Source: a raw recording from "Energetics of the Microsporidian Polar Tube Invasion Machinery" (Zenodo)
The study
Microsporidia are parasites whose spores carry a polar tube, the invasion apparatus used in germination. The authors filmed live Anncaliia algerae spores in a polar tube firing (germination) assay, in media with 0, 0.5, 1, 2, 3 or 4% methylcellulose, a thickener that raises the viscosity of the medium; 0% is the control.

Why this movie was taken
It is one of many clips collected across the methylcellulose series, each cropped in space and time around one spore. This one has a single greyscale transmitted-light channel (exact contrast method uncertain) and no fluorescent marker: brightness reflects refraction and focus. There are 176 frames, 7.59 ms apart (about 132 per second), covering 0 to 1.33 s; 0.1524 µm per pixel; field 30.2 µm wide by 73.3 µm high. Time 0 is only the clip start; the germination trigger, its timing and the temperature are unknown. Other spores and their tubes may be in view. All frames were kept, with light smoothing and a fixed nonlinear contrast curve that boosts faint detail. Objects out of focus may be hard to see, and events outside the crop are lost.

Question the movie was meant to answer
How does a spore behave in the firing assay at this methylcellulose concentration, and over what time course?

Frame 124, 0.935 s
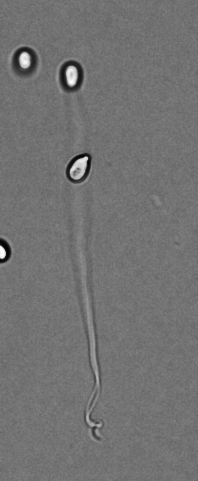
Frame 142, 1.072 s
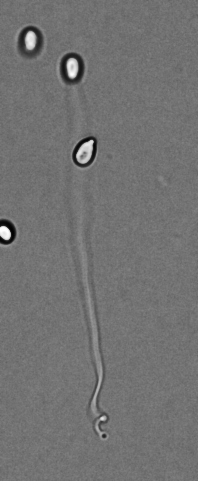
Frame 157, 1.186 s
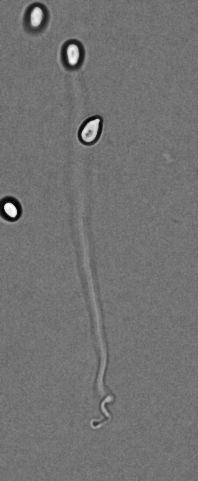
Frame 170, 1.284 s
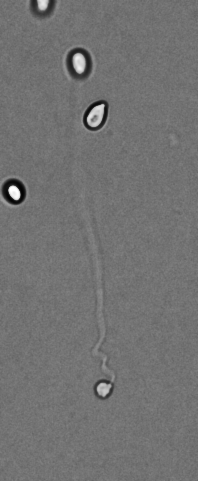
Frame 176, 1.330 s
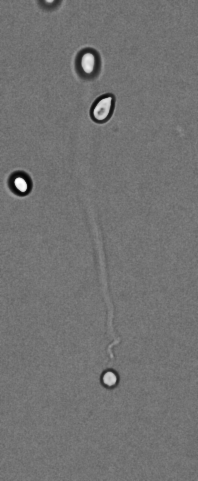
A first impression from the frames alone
The loaded tube may act as an elastic reservoir that squeezes the sporoplasm out. Three changes overlap between about 1.19 and 1.28 s: the droplet swells to about 3 µm, the shaft loses much of its contrast, and the visible contour shortens from about 57 to 47-48 µm. A 3 µm sphere holds about 14 µm³. A tube 55 µm long with the reported loaded width of about 0.6 µm would hold about 15 µm³ if its whole cross-section were cargo. Much of the droplet could therefore already have been lying in the tube before it appeared, with wall recoil as well as spore pressure expelling it. This is a volume argument, not a measurement: the droplet's rim is partly optical and tube width is not resolved here. It goes beyond the notes' view that recoil follows falling pressure.

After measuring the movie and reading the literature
Parasite tube fades and shortens as droplet grows
In five of five measured clips a droplet began to form at the tip of the parasite's injection tube before the spore was visibly pulled in or the tube snapped straight, but much of the droplet's growth then overlapped with that shortening, so whether the tube wall squeezes the cargo out remains untested.

The tests that would settle this finding (calibrated cargo mass, tube width, cutting the tube near the spore) cannot be run on these films. Elastic squeezing is therefore untested as a cause. What can be judged is the order of visible events.

A germinating microsporidian spore sends its cell contents through a thin tube and out as a droplet. In the main clip the droplet reaches 2.90 µm at frame 163 and 3.28 µm at 176, the spore-to-droplet distance falls from 56.1 to 48.15 µm, and shaft signal falls to about 40% while a tube-free control stays flat. The first reader's observation is confirmed.

In 5 of 5 measured clips the droplet appears before the spore is visibly pulled in or the tube snaps straight. One of these, 0.5% spore 9, already straightens as its droplet appears, so 4 of 5 are clean. Shortening is not merely an after-effect: in four clips 39-71% of apparent droplet growth came after it began, and in 0.5% spore 5 the droplet jumps as the tube snaps straight. It mostly followed growth in 2 of 3 clips where both were tracked, and was nearly synchronous in the third.

In 2 of 5 clips fading runs from the spore towards the tip, as expected if the tail of the cargo is leaving the spore, and in the same two the tip region dims as the droplet appears, as expected if a stretched tube decompresses there. Two other clips are too noisy and one shows no clean order. Whether the middle fades last depends on the threshold.

The volume argument fails. The same edge rule gives resting spores 25-28 µm3 against a published 8.8 µm3, and a 0.6 µm tube 55 µm long would hold more than a whole spore.

No projection or averaging is involved, but these are cropped single-plane films with smoothing and a nonlinear contrast curve. Tilt could mimic some shortening and defocus some fading; the main spore blurs from frame 162. Defocus alone does not easily explain 0% spore 12, whose shaft fades in place while neighbours keep contrast.

The source paper proposes spore buckling or bubbles for the final push and does not offer tube recoil in the passages read. The nearest paper, PMC10931468, already reports wide loaded and narrow empty tubes and likens remodelling to recoil; others report elasticity and shortening. What is left as new is only the timing, and early tip dimming in two clips.

Verdict: real observation; cargo waiting in a stretched tube is plausible; a contribution from recoil is possible, main-driver status unlikely and unproven.

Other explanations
Rivals overlap, so probabilities do not sum to 1.
(a) Elastic tube recoil as main driver: about 15%. As one contributor: about 40%. For: tip dimming (2 of 5) and growth during the snap or pull-in. Against: spore-end fading and earlier droplet onset.
(b) Spore-wall buckling or bubble formation starts the push (source paper's proposal): about 50%. For: droplet begins before shortening; published buckling in 22 of 25 germinated spores. Untested here: no buckling time could be read.
(c) Water uptake enlarges the droplet: about 50% as contributor. For: 1% spore 7 grows from 3.36 to 3.65 µm over f259-280; sporoplasms enlarge over minutes in print. Against as sole cause: the fast rise takes tens of ms.
(d) Fading is optical only: about 15%. For: main spore blurs from f162; tube leaves its trace at f169-170 in 0.5% spore 5. Against: the 0% spore 12 shaft fades without sideways movement while nearby spores keep their contrast.
(e) Tube is the sole store: not excluded, but needs about 0.4 µm width for a 7 µm3 droplet (arithmetic).

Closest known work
NEAREST: PMC10931468 (opened). Vairimorpha necatrix tubes with cargo >120 nm, empty ones narrower with thicker wall; remodelling 'likely in response to the hydrodynamic pressure' and likened to mechanical recoil; shortening after emergence. Differs: static ultrastructure, no frame-by-frame order.
PMC7526891 (opened): A. algerae tube shortens about 3%, E. hellem 24%, 3 s after expulsion; nuclei pause in the tube. Here straight distance falls about 14% in one clip, not directly comparable.
PMC10865828 (opened): N. bombycis tubes 80-110 nm without and 120-205 nm with vesicles, called elastic.
PMC10468886 and PMC10381864 (opened): reviews; tube enlarges up to 600 nm for cargo, the first also says it then rapidly shortens.
PMC10942582 (opened): competing drive.
PMC6944765: could not be opened. Frixione 1992: not read.
LEFT AS NEW: only the frame-by-frame order of droplet, fading and shortening, and early tip dimming in 2 of 5 clips.

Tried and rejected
Volume matching rejected: the same outer-rim threshold gives resting spores in this clip 25-28 µm3 and the droplet 18 µm3, against a published 8.8 µm3 per spore. A 55 x 0.6 µm tube (15.6 µm3) would hold more than a whole spore; at 0.12-0.2 µm (other species) it holds 0.6-1.7 µm3. Scaled droplet about 5.5-6.5 µm3 (inference).
Claim 'shortening is only a follower' withdrawn: 39-71% of apparent growth follows its start in 4 clips.
Claim 'middle fades last' narrowed: depends on threshold.
0.5% spore 9: no clean fading order; bins nearest the spore first brighten to about 1.3.
1% spore 7: front noisy, one far bin falls as early as f243.8.
Main-movie static-line trace contaminated by the neighbour spore and drift; box measure used.
0.5% spore 5 after f169: tube leaves trace, not used.
Spore-centre brightness as buckling clock: noisy.
Main droplet size before f156 is the hooked tip.
Tube width: unresolved, not measured.
Not run: contour tracing, 4% clip, quantitative phase, cutting the tube.

